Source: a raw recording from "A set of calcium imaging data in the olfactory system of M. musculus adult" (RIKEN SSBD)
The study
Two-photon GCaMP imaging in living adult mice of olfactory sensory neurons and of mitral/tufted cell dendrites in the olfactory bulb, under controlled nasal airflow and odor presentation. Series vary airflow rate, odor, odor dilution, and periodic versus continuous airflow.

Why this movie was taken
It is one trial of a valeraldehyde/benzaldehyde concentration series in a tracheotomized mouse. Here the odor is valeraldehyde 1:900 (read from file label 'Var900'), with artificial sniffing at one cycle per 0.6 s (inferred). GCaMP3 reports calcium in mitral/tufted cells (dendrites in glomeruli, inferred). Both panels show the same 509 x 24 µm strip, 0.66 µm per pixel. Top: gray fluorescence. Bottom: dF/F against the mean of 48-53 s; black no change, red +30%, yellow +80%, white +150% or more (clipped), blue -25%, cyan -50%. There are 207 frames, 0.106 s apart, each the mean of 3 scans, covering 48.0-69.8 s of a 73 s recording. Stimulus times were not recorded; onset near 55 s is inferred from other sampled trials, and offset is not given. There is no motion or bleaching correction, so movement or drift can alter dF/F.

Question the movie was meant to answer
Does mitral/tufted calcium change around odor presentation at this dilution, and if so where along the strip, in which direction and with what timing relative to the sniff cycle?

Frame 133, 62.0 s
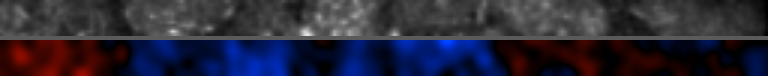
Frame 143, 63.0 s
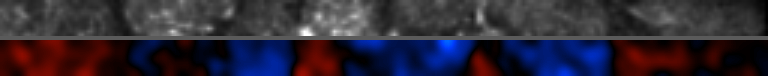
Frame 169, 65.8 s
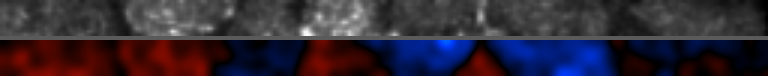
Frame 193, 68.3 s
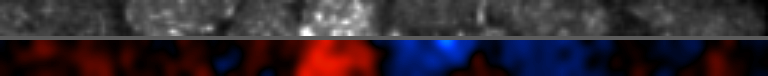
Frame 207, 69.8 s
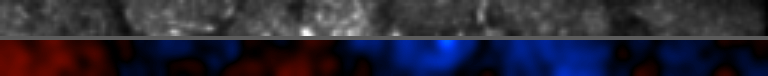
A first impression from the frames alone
The most strongly excited glomeruli stay below baseline and nearly lose their airflow rhythm for over 7 s after the response ends. Seen: after the broad tuft collapses near 62.0 s, this pair sits about 10-14% low to the end while the outer grainy tuft, opposite end and round glomerulus swing at or above baseline. The broad tuft begins to recover near 68 s and its neighbour does not. Rhythm is lost together with the mean, which suggests weak sensory drive or blocked transmission and not only a dimmer signal. Established: sensory adaptation and GABA-B presynaptic inhibition both exist in this circuit. Inference: the depression is glomerulus-specific and follows the odor drive, because the earlier notes report that benzaldehyde in the same strip left low the glomeruli that odor excited, not the broad tuft. Puzzle: the neighbour was driven for only about 1.5 s, yet it recovers less than the broad tuft driven for 6 s.

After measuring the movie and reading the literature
Strongly odor-driven glomeruli stay low and quiet afterwards
In two trials of one mouse, all four strong odor responses in patches of the olfactory bulb were followed by 7 seconds or more of below-resting calcium signal with little of the usual rhythm set by clean airflow, and in two of the patches this happened only with the odor that excited them strongly.

First, what could not be tested or came out against the reading. There are two trials from one mouse, no blank and no dilution series; only M/T dendrites were imaged, so the cause is untested. A paired comparison of the seven glomeruli across odors is not significant (rho -0.43, p 0.34), and the neighbour goes deeper with the odor that gives it the smaller peak. Rhythm partly follows mean: before odor, swing grows with cycle mean in 6 of 14 glomerulus-trials (p<0.05), and for the broad tuft that relation, extended far beyond its range, could account for its flat trace.

What is seen: clean-air sniffs make glomeruli rise and fall. After valeraldehyde, the broad tuft averages -17.5% and its neighbour -19.2% from 62.5 s to the end, with over 90% of frames below the lowest baseline frame. Rhythm falls to 4% in the broad tuft before partial return at 66-67 s, and to 8% in the neighbour by the end. The round, outer grainy and left-end glomeruli keep 94-129%. The split is not clean: the small glomerulus stays low with little rhythm for 2-3 s, and the right end loses about half its rhythm, after peaks of only 56-61%.

With benzaldehyde in the same strip, the small tuft and the neighbour are strongly excited and go low (-21%, -30%), while the broad tuft is weakly excited and keeps its rhythm. Thus 4 of 4 strong responses are followed by a lasting low mean and 0 of 10 others are, but odor dependence rests on two glomeruli. Shift, uniform bleaching and frame repeats do not produce the pattern. A synthetic quarter-size rhythm is recovered in both neighbours, so display coding did not erase it there; the test was uninformative for the benzaldehyde small tuft. The excerpt ends at 69.8 s, so full recovery is unseen, and odor offset near 62 s is inferred.

I favour reduced sensory drive, about 50%: habituation in similar imaging spared nerve-evoked responses, and M/T suppression usually accompanies reduced glutamate. Inhibition within the glomerulus and intrinsic after-currents remain open. The neighbour's low end point is unexplained; strong input that silences itself early is a guess.

The nearest opened paper is PMC4585128, on slower habituation tested with odor pulses. What remains possibly new is the seconds-long undershoot with reduced clean-air rhythm in just-driven glomeruli. The probable source paper was not open, nor were two relevant papers. Sensory-terminal imaging with blanks and GABA-B block would decide.

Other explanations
1. Inhibition within the glomerulus, presynaptic GABA-B or onto M/T (about 25%). For: local, follows excitation. Against: 7-11 s is long. Not excluded.

2. M/T-intrinsic after-current, pump or depletion (about 15%). For: follows peak M/T calcium. Against: the neighbour outlasts the broad tuft with smaller integrated response (263 against 703 %·s) and is deeper with the smaller peak.

3. Lateral inhibition (about 5%). Round and left-end glomeruli dip during odor and return or rebound within about a second near 62 s, suggesting a separate process. The small glomerulus with valeraldehyde stays low 2-3 s longer, so the separation is not clean.

4. Motion, bleaching or blood absorption (about 5% together). Motion and uniform bleaching are disfavoured by the checks; blood volume was not measured.

5. Cross-cutting: indicator or calcium non-linearity shrinking the rhythm at low mean. Real possibility for part of the rhythm loss; it would not explain the low mean.

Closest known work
NEAREST OPENED: PMC4585128, GCaMP2 postsynaptic glomerular imaging: 30 s odor reduces later odor responses for minutes, attributed to sensory-neuron adaptation. Same: input-linked loss of responsiveness. Differs: tests odor pulses from about 30 s-1 min on and finds reduction uniform whatever the response strength, whereas here strongly driven glomeruli are singled out. Left as new: seconds-scale baseline undershoot with reduced clean-air rhythm.
- PMC8474650 (passages; abstract): bulb output adapts beyond its input to repeated odor; no post-odor airflow rhythm in passages read.
- PMC8059884 (passages; abstract): M/T suppression accompanies reduced glutamate; scored only until 0.5 s after odor.
- PMC3578271 (opened): odor-inhibited juxtaglomerular neurons resume rapidly, 4/7 with rebound, like the round and left-end glomeruli here.
- PMC13116878 (opened): basal map depends on airflow and sensory firing; seconds after odor not examined in passages read.
- PMC11908152 (opened): high-affinity inputs give outputs that fall at high concentration; bears on the neighbour's early collapse.
- PMC4672005, PMC5890244, PMC3610170 (passages): no matching post-odor result in passages read.
- Connelly 2015 (PMC4299258), Patterson 2013 (PMC3761593): not open.

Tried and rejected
- Dose law across odors within glomeruli: not supported (n=7, rho -0.43, p 0.34).
- Clean all-or-none split at the rhythm level: rejected; small and right-end glomeruli with valeraldehyde lose much rhythm after peaks of only 56-61%.
- Rhythm loss as independent proof of weak sensory drive: rejected for main broad, where the pre-odor swing-mean relation could account for it.
- Integrated output as sole cause: contradicted by the neighbour.
- Fixed low glomeruli: rejected by the broad/small switch.
- Any response leaves lasting depression: rejected; round peaked at +92% and was +3% later with rhythm 1.20.
- Duplicated frames, saturation, shift, 8-bit coding: no adequate effect found, except that the coding test is uninformative for the benzaldehyde small tuft.
- Dark gaps as a reference: discarded for spill-over.

